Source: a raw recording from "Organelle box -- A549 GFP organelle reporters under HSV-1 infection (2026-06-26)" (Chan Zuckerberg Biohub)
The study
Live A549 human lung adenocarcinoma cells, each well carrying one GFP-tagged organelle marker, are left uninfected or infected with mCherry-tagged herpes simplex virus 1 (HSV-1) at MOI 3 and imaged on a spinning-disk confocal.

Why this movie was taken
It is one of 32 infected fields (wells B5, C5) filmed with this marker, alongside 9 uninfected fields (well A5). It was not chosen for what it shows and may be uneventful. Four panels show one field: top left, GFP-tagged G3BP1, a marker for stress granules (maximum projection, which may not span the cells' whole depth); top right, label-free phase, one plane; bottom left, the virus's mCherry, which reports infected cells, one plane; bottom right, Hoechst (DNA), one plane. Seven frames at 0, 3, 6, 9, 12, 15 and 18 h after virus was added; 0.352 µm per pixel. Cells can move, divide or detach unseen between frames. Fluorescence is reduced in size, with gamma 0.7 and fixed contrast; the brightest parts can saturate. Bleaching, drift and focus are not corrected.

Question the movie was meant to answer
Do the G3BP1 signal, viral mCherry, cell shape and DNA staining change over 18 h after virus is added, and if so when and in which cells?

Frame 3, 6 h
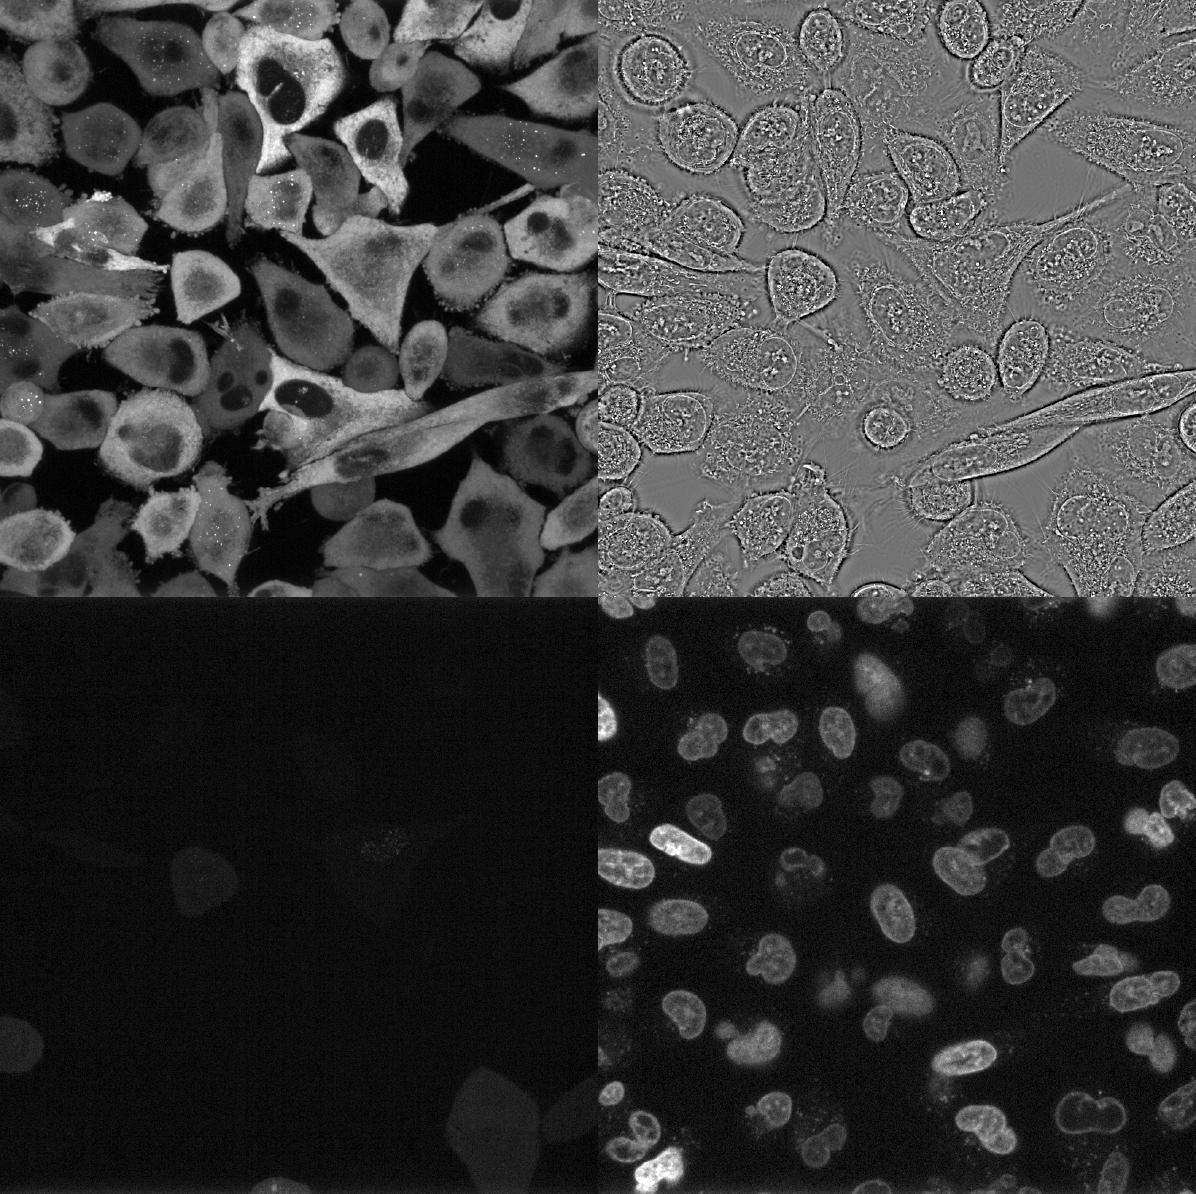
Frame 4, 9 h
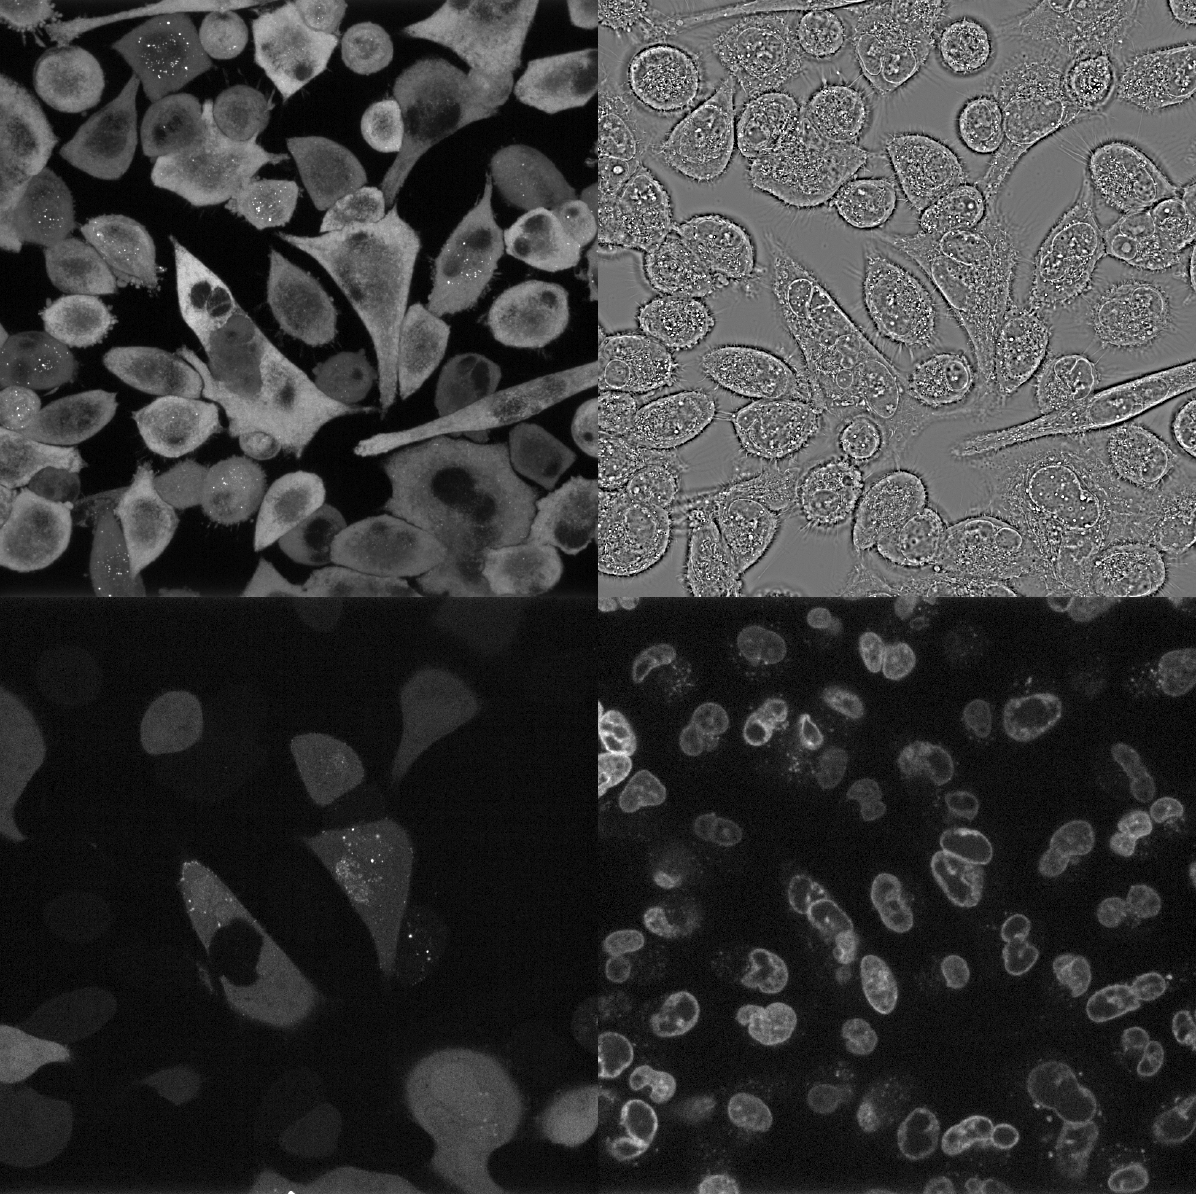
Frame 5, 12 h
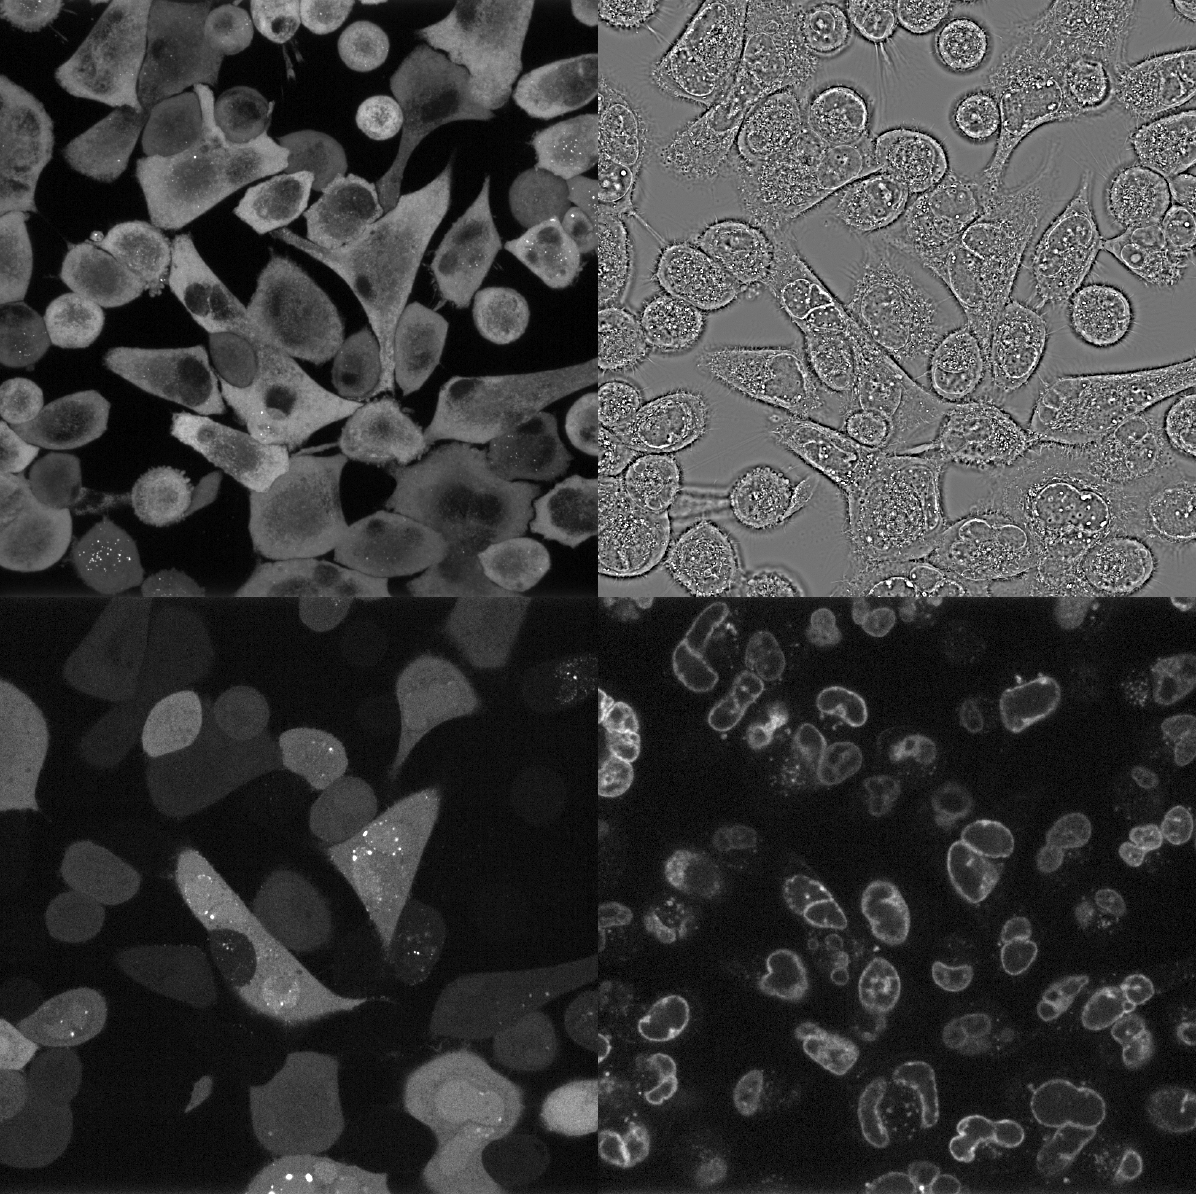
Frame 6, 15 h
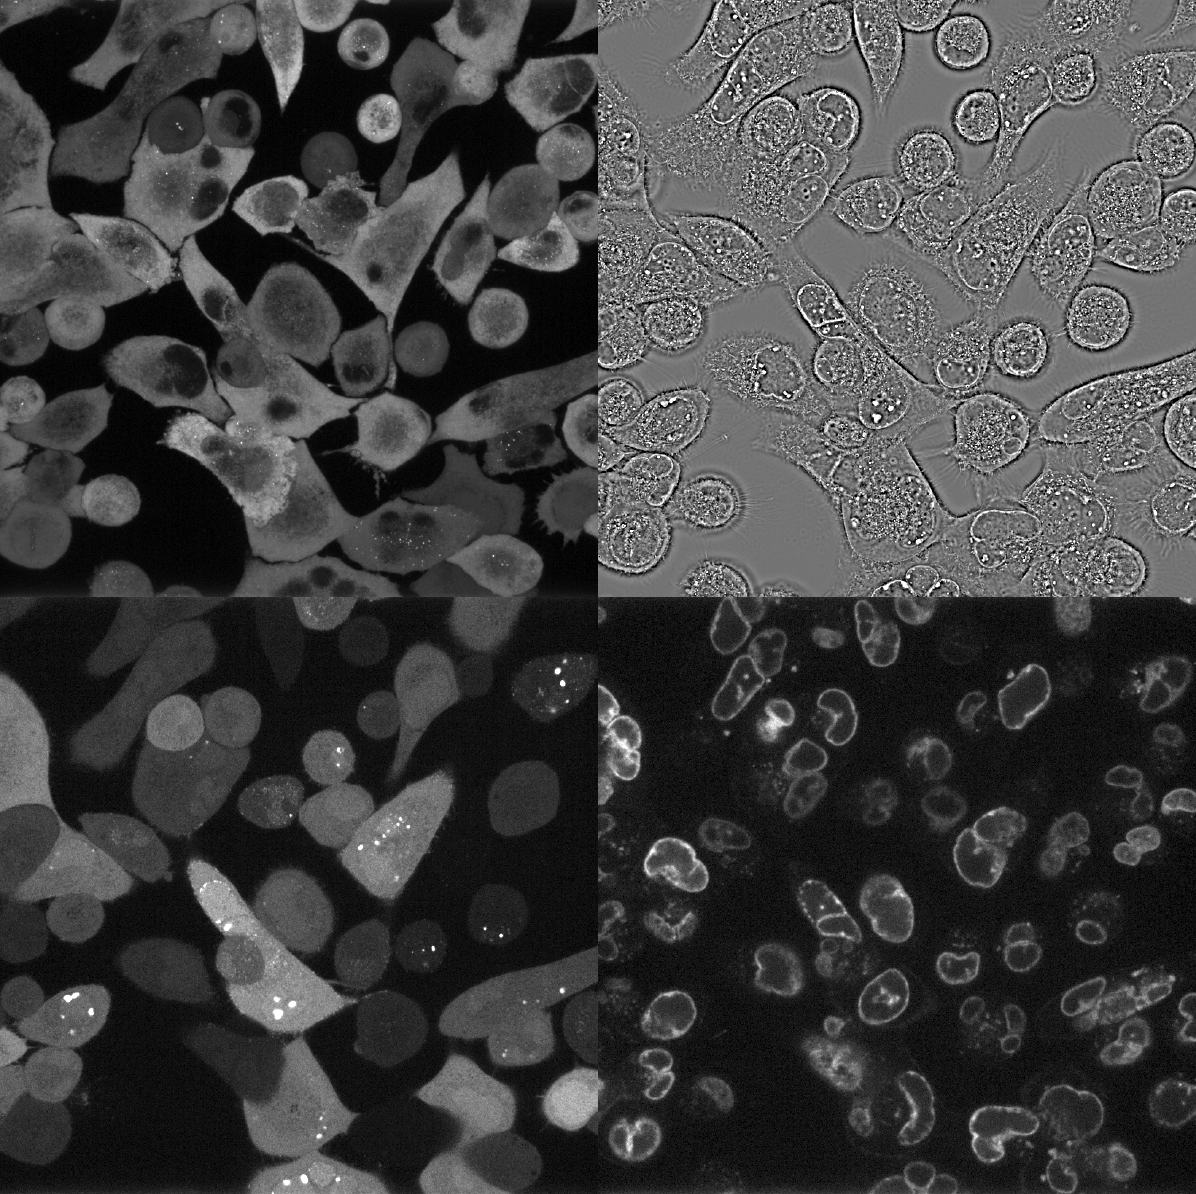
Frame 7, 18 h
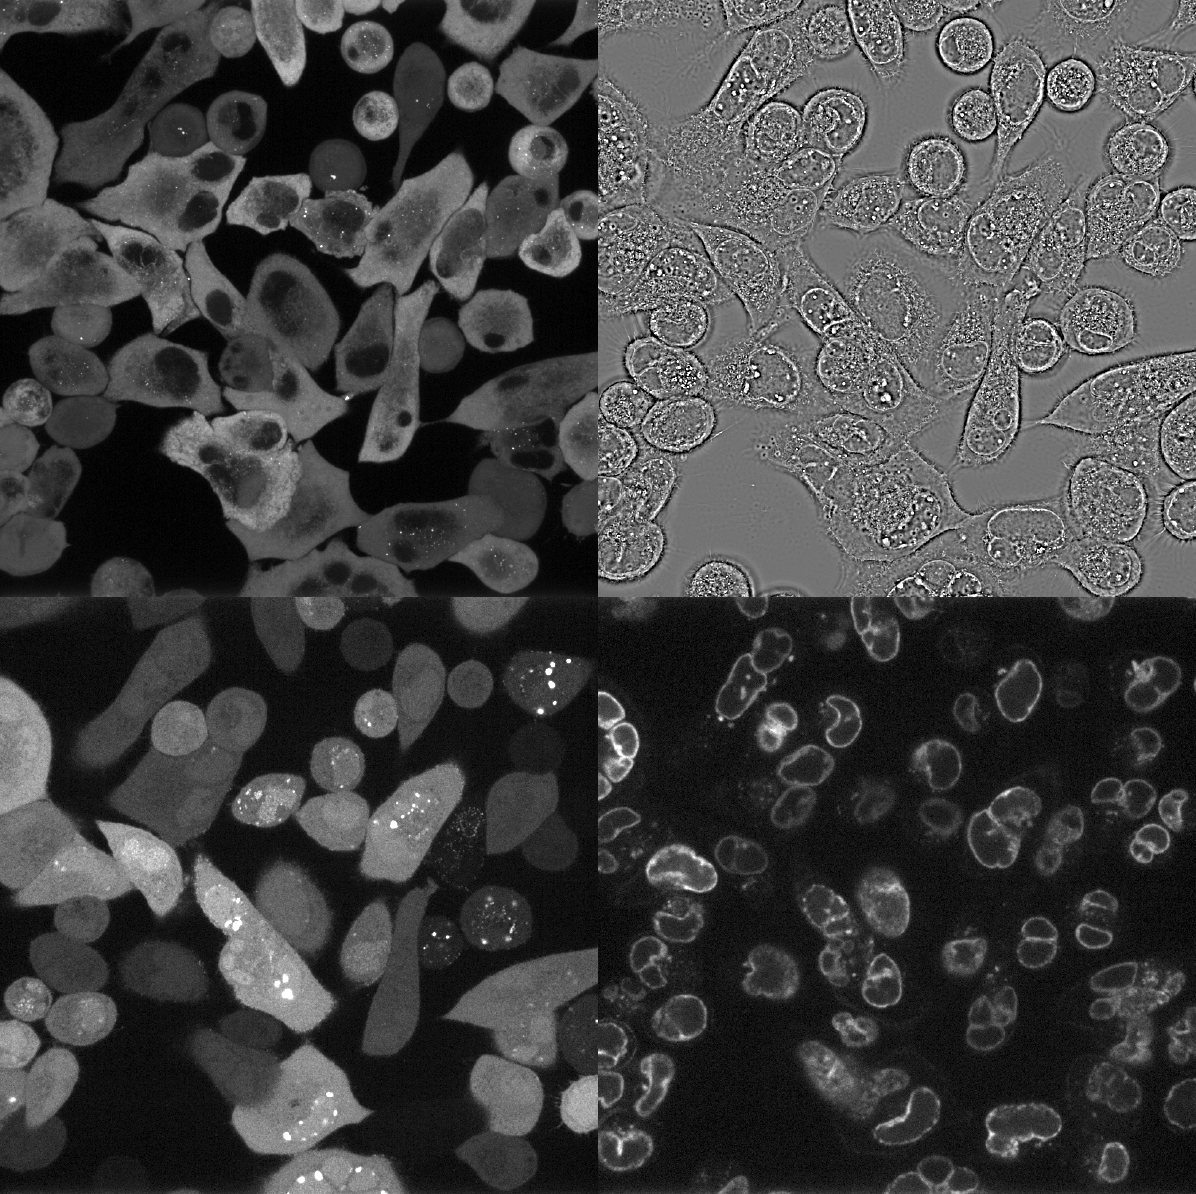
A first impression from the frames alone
Late burst of G3BP1 foci in a cell whose nucleus was remodelled hours earlier but whose reporter stays almost off. Seen: DNA is rimmed around a dim interior by 9 h, G3BP1 is largely diffuse at 12 h, dozens of small foci are present at 15 h and still at 18 h, and mCherry stays near background while neighbours brighten. Known: stalled translation initiation condenses G3BP1, and HSV-1 normally counters this. Inference: the infection may have reached nuclear remodelling and then lost translation, which would both form foci and silence the reporter. Weak late gene expression, or a genome expressing the reporter poorly, could also explain it. The order (nucleus first, foci at least 3 h later, reporter absent) would separate replication from late protein output in a single cell.

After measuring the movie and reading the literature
Late stress-protein specks in weakly reporting herpes-infected cells
In one herpes-infected lung cell, DNA moved to the edge of the nucleus first, specks of the stress-granule protein G3BP1 came hours later, and the virus's red reporter stayed very faint; one other cell of the few followed repeated the order with a brighter reporter, and others with specks broke it, so the cause is untested.

The observation holds in one cell; its cause is untested. The stains that would decide (phospho-eIF2α, TIA1, a viral replication protein, puromycin) do not exist here, and the statistical link between specks and weak reporter is marginal.

The cell in C5_12 can be followed from 6 to 18 h. Its chromatin starts moving to the nuclear edge at 9 h, in one lobe, and is clearly rimmed from 12 h. G3BP1 is smooth at 6 and 9 h, shows one or two specks at 12 h, 13-16 at 15 h and 7-8 at 18 h. The specks are one to two pixels wide, unsaturated, and without counterpart in mCherry or Hoechst. The reporter is low, not off: 0.3 above nearby background at 9 h, 2.05 at 15 and 18 h, when the typical cell is over ten times brighter. Whether it plateaus depends on the measurement. The G3BP1 panel is a maximum projection, so spreading or overlap could inflate counts, though hardly from two to thirteen or more.

Speck density is several-fold higher in all four infected fields than in the two uninfected ones from 6 h. At 18 h, 6 viewed cells across the four infected fields combine a clear rim, low mCherry and specks. The full order was followed in 2 cells, and the second, in C5_5, has a brighter reporter. Two other rimmed cells broke the order, with specks already at 6 h. Among rimmed nuclei at 18 h, 7 of 31 low-mCherry and 7 of 88 other cells had three or more specks (p 0.048, one false hit included); at 15 h, 3 of 18 and 5 of 81 (p 0.16); rank correlations at 12-18 h are null. Some bright cells carry specks.

There are also reporter-dark cells with specks from 6 h and textured nuclei, perhaps abortive infections or bystanders.

Translation loss silencing the reporter is therefore a possibility, not a finding: the reporter was weak before the specks. Independent condensation in weakly reporting cells is almost as likely.

The nearest paper opened, PMC4810271, reports late granules with vhs-defective HSV-1 but not with standard strains. PKR activation with poor late protein follows ADAR1 loss, and small G3BP1 bodies in A549 can depend on RNase L. What remains as new is the single-cell order, in two cells.

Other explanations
1. Weak or late reporter expression, with G3BP1 foci arising independently in some infected cells (35%). For: mCherry low at 9-12 h before foci; bright cells form foci; null rank correlations in rimmed cells at 12-18 h. Against: the marginal 18 h enrichment.
2. The target belongs to a wider class of arrested or abortive cells (10%). For: mCherry-dark cells with foci from 6 h, e.g. C5_5 (144,322), (296,152), B5_13 (469,153); among automatically unrimmed nuclei foci go with low mCherry (9 h rho -0.33, n 144; 15 h rho -0.28, n 77; 18 h rho -0.20, p 0.15). Against: those nuclei are textured, the target's is rimmed and its foci are late.
3. Paracrine granules in uninfected neighbours (under 5% for the target; possible for the dark, textured cells). Described for another virus (abstract). Against: remodelled nucleus and measurable mCherry.
4. Artefact (about 5%). Bleed-through and saturation excluded. Maximum projection, cell spreading between 12 and 15 h or an overlapping cell could inflate the count; not testable without stacks.
5. RNase L-dependent bodies rather than stress granules: small size fits A549; not separable here, and contained within the best explanation.

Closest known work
NEAREST, opened at passages: PMC4810271, a review: stress granules do not accumulate with HSV-1 strains F and KOS, but form spontaneously late in vhs-defective HSV-1. Same: late granules in HSV-1 infection. Differs: mutants and populations. Left as new: the order of nucleus, foci and reporter in single living cells, in 2 cells.
PMC6821131 (passages): vhs nulls trigger PKR and stress granules in restrictive cells and impair true-late mRNA translation. Same pairing of granules with poor late expression; differs in mutant virus.
PMC12011305 (passages): without ADAR1, HSV-1 overactivates PKR and loses late protein; knock-down in A549 also activates PKR and lowers replication. Differs: depletion, no G3BP1 imaging in passages seen.
PMC7008361 (passages): RNase L makes small G3BP1 bodies in A549 after poly(I:C). Same look and cell line; not HSV-1.
PMC6570482 (passages): single-cell HSV-1, antiviral programme in rare abortive cells. Differs: abortion before replication compartments; no stress-granule passage returned.
PMC12153267 (passages): late-protein heterogeneity between HSV-1 infected cells.
Abstracts only: PMC8976915, paracrine granules in calicivirus bystanders; PMC6832731 and PMC5378911, HSV-1 marginalises chromatin.

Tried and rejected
A first, loose spot detector found 22-67 'spots' per 10,000 pixels in all movies, most in uninfected cells; it was picking up cytoplasmic texture and was dropped. Felzenszwalb segmentation over-split cells and was not used. A check returned nothing and was rerun in parts. A hand-polygon rim ratio failed at 15-18 h (0.99, 0.90) because its threshold lost the dim interior; automatic nuclei replaced it. The 9 h test in rimmed cells (4/8 against 0/42) is not used because the hits proved mostly textured nuclei on viewing. One 18 h low-mCherry hit, C5_5 (121,293), is textured; among the brighter hits B5_2 (54,434) and C5_5 (507,553) are also doubtful, the first because its specks lie in a neighbouring cell. C5_12 (511,441) is an overlap, so its mCherry is not trusted.

